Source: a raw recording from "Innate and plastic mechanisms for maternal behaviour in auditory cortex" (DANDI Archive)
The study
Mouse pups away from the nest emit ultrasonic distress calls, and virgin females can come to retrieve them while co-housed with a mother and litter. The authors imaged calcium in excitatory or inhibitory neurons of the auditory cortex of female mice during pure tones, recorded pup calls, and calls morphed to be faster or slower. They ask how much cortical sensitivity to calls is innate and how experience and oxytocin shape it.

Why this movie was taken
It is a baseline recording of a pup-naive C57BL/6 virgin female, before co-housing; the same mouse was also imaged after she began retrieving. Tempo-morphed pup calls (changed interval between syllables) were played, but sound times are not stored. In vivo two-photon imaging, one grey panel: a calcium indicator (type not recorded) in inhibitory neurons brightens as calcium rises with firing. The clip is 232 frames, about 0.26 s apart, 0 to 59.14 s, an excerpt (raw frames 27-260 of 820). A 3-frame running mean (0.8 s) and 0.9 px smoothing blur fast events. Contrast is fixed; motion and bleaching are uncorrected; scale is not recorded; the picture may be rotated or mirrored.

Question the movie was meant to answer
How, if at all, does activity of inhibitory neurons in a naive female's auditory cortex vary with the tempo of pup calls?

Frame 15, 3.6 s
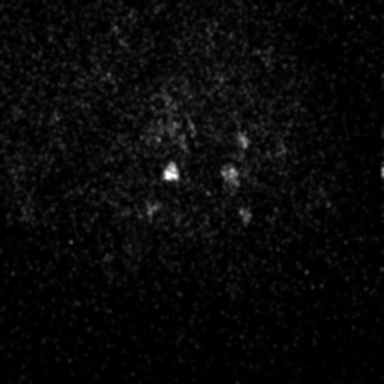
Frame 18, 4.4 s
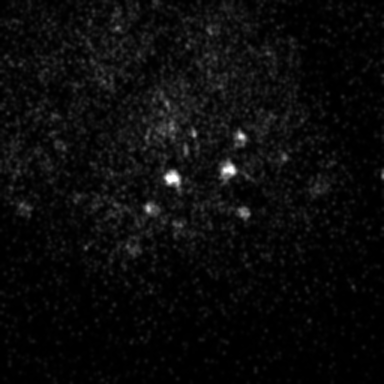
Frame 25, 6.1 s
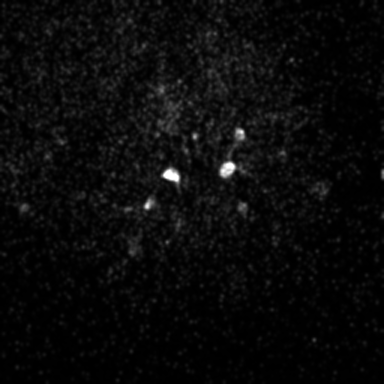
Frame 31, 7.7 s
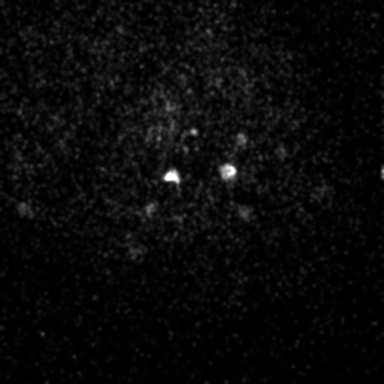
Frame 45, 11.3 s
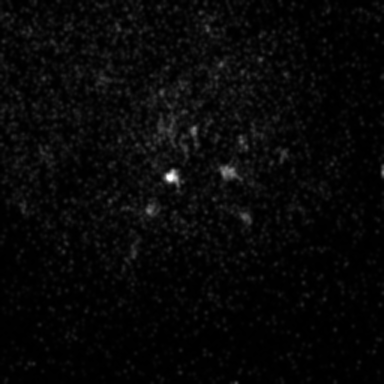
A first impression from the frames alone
The jolts fall close to multiples of 40 raw frames, so the 10 s cycle may be locked to the acquisition as well as to a sound. The clip starts at raw frame 27. The noted jolts (about 3.3, 13.8, 23.8, 34.2, 44.3 and 54.3 s) therefore fall near raw frames 41, 82, 121, 161, 201 and 240, allowing an error of one or two frames. The steepest neuropil climb follows a few frames later. Triggered trials of 40 frames would give this phase. Part of each jolt could then be a join between trials, because a 3-frame mean across a join superimposes two tissue positions and makes a soma look tall or two-lobed. If the laser was off between trials, recovery from bleaching or scanner settling at trial start could add brightness followed by decay. Against a pure join are the climb over about a second, the unequal decay times, and shapes that keep changing for more than two frames. In addition, 820 is not a whole multiple of 40. Sound-evoked calcium just after a trial start remains the best reading, but the evidence for a startle twitch is weaker than the notes imply.

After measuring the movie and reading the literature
Brain jolts lock to every fortieth imaging frame
In one recording, the tissue jumped for about one frame and moved back in five of six cycles, each exactly 40 imaging frames (about 10 seconds) apart, and the neurons then brightened; this rules out a simple join between recorded pieces and fits a timed sound that makes the mouse twitch, although neither the sound nor the mouse was recorded.

What could not be tested comes first: sound times, behaviour and unaveraged frames are missing, so the sound and the twitch are inferences.

The first reader noticed that jolts and shared brightenings fall near multiples of 40 raw frames, and suspected a join or a laser restart. The timing is right. Neuropil rises in 6 of 6 cycles, every 40.01 frames, within 0.56 frame. At the recorded rate this is 10.24 s, so an independent 10 s clock would have slipped. The rhythm follows the frame count.

A pure join does not survive. Subtracting neighbours in a 3-frame mean gives the difference between raw frames three apart. A simulated lasting step gives 1, 1, 1, 0; a single displaced frame gives 1, 0, 0, -1. The brightest cell gives 1.00, 0.13, 0.14, -1.19. Leaving each cycle out, entry is seen in 5 of 6 cycles and reversal in 6 of 6. The tissue is displaced for about one frame and returns. The averaging explains the tall somata, not the rhythm or the return.

The lock is not exclusive. The largest pulse of all, at frame 59, comes about a second after a locked one, and pulses at 200, 212 and 223 match the two weakest locked events. Some movement is therefore unrelated or delayed.

A one-frame scanner glitch is the chief technical rival. Cells on nearly the same rows move oppositely in the six-cycle average, which favours tissue deformation or a depth change, but single cycles are too noisy to show it and the picture may be rotated. Laser recovery is unlikely: neuropil climbs for about a second and cells change by unequal factors, though one dim patch rises beyond its s.d. in three of six cycles.

The 40-frame rhythm is clear in 3 of 5 other movies, two of them from the same mouse, and poor in two. Pooled over 25 cycles, 19 rise after 40n, but windows a few frames earlier do better, 22-23 of 25, so exact phase across recordings is uncertain. Jolts cannot be tested there because of heavier averaging.

The best account is a sound about every 40 frames, a small twitch (0.65), then calcium responses (0.85). A click from the rig would look the same. The reader's frame lock and sound-evoked reading are supported; the join and the restart are not.

The source paper could not be opened, so its Methods may state the interval. The nearest paper opened, PMC13326863, already shows sound-triggered whole-body twitches during auditory cortex imaging. What remains is one probable case in one pup-naive female: useful as a motion warning and for guessing sound times.

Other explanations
1. JOIN BETWEEN TRIALS. Simulated on this image, a lasting step gives 1,1,1,0 and a one-frame pulse gives 1,0,0,-1. Data: 1.00, 0.13, 0.14, -1.19, reversal in 6/6. A pure step is excluded as the shared component. The step score is also high in soma A (97th-99th percentile in 5 of 6), as any entry raises it, so small extra steps are not excluded. One corrupted or displaced first frame of a trial would also make a pulse and is covered by rival 2. Likelihood 0.04.

2. SCANNER SETTLING OR TRIGGER GLITCH for one frame. Predicts a common offset on the same lines. A and B, on nearly the same rows, differ in the average, but single cycles are noisy and the picture may be rotated; a focus jump could also do it. This is the main surviving technical rival. Likelihood 0.15.

3. LASER-OFF RECOVERY. Predicts common gain and instant peak. Neuropil climbs for about a second and cell changes differ. One dim patch rises in three cycles beyond its s.d. Likelihood 0.04.

4. SELF-PACED MOVEMENT. Explains off-phase jolts, not a 40.01-frame period. Likelihood for the locked set 0.03.

5. RIG CLICK startling the mouse. Not separable from the call; counted within the 0.65.

6. MOTION-MADE BRIGHTENING. May add to single cells; neuropil remains raised for seconds after the jump. Contribution untested without a calcium-independent channel.

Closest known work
PMC13326863 (opened, passages): nearest. Sounds trigger brief whisking with whole-body twitches in head-fixed mice during two-photon imaging of auditory cortex, latency 67-100 ms. Same: brief movement near sound onset with auditory cortical activity. Differs: tones, excitatory cells, filmed behaviour, movement measured on the body. Left as new: only a probable tissue-displacement counterpart in one pup-naive female's inhibitory-cell recording.

PMC9905016 (opened, passages): small stereotyped sound-evoked movements, some under 50 ms, explain sound-evoked activity in visual cortex. Differs: visual cortex, electrodes.

PMC9010453 (opened, passages): scanner noise as a two-photon confound; bears on the rig-noise rival, no jolts in the passages read.

PMC7318612 (not opened, abstract): depth-motion artefacts in behaving mice.

PMC13321355 (opened): pup-call responses across the maternal brain; no twitch in the passages returned.

PMC8387235 (opened): no match for the imaging terms.

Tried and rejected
Whole-field registration did not isolate the jolts. A first soma moment analysis used a misplaced box and was discarded. Gradient fits per soma were noisy. Folding neuropil at 40 frames gave adjusted R2 of 0.61 in the main clip, 0.47 rec_15980602, 0.33 rec_15980670, 0.22 rec_15980892, 0.02 rec_15980678 and -0.11 rec_15980808, so a fixed waveform at 40 frames is weak in three. Vertical soma spread over three frames is highest at the jolt phase (3.89; next highest 3.65 and 3.59 at adjacent phases). One script crashed before its last part, redone in a check. Added on review: leave-one-out pulse test, simulated join and pulse, and pooled phase scan of the other movies.

PROCESSING CHECK. The 3-frame mean spreads a one-frame event over three frames and makes the elongated somata; it cannot create a 40-frame rhythm or the reversal, and its effect was modelled. Excerpting leaves only six of about 20 cycles. Smoothing and 8-bit contrast add noise to differences. The averaged projection is circular at its first value; leave-one-out removes this.

